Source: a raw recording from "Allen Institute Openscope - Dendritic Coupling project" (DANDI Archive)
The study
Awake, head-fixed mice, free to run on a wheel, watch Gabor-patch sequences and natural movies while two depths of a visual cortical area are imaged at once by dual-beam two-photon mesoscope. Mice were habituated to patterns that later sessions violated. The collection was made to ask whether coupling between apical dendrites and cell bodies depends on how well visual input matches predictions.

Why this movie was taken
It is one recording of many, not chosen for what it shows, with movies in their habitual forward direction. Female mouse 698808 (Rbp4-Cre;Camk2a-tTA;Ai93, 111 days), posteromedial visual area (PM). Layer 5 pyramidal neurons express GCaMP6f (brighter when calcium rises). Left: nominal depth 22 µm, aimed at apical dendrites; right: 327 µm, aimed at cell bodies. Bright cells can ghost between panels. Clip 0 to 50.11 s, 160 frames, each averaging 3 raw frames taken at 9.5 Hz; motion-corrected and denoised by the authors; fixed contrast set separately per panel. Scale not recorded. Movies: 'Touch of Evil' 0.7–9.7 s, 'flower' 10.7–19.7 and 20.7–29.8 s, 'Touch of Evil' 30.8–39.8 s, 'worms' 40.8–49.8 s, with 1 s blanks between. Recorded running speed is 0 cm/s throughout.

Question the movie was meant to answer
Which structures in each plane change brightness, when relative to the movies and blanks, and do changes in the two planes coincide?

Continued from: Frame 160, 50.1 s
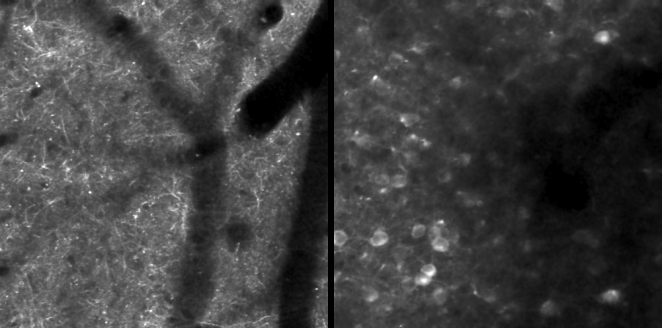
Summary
Layer 5 pyramidal neurons receive input on deep basal dendrites and on apical tufts near the surface. Known from other work, back-propagating spikes and dendritic calcium spikes can link the two. Here, with the mouse stationary, single somata or small groups rose and fell, mostly within one or two seconds, while many bright somata stayed nearly steady. Strong bursts came from an upper soma (2.5 and 33.1 s), an upper-edge soma (12.3 and 25.5 s), two lower-cluster neurons (33.1 and 37.8 s), a second upper neuron (38.8 s) and a far-corner neuron (45.4 s); the later ones lit their dendrites, probably by back-propagating spikes. Groups of tuft branches flashed at 8.5, 14.2, 21.4, 36.2, 38.8, 40.0, 46.3 and 49.5 s. Between these, brief diffuse rises swept both planes, largest at 15.1–15.8 s and 45.1–45.4 s. Calcium clearance probably ended most signals. Neither plane responded as a population to movie onset or consistently to offset.

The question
Largely answered for structure and timing, partly for cause. Shallow segments, beads and puncta changed, as did deep somata and processes, during both movies and blanks. Single cells gave little evidence of visual locking: the upper-edge soma fired 1.6 s into the first 'flower' and 4.8 s into the second. Diffuse rises came 4.2–5.1 s into both 'flower' showings, but also 4.3 s into 'worms', so content need not be the cause. The planes often coincided. Two soma–tuft pairings repeated with the same branches: a lower-cluster cell at 14.2 and 46.3 s, and the far-lower cell at 40.0 and 49.5 s. These two, and the pairings at 8.5, 21.4 and 38.8 s, also recur in a recording of the same field four days earlier, so they probably join soma and tuft of single neurons. Other bursts had no matching tuft flash in view (5.4, 25.5 and 34.0 s), as expected if weak bursts fade on the way up [PMC6974354] or tufts lie outside the plane. No trunk is visible, and the frame time cannot show which end led.

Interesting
Dendrites dimmed before their soma at 38.8–39.1 s and again at 45.7–46.6 s. Thin branches may clear calcium faster, or later spikes may invade them less. Confidence is moderate, because saturation could hide somatic decline. Unsaturated traces at the full frame rate, with patch-clamp recording of spikes, would test it.

A long deep process lit at 15.8 s without a clearly active parent, during the largest diffuse rise. It could reflect a local dendritic spike, or a dendrite whose parent lies outside the plane. Confidence is low. Volumetric imaging with single-cell labelling would trace the parent; local glutamate uncaging could test whether the branch spikes alone.

The diffuse rises raised both planes by roughly 10% within a second although running stayed at zero. Common visual drive, arousal or spontaneous network events could cause them. Confidence is low from one short clip. Pupil and face video across many repeats and matched blank periods would separate these.

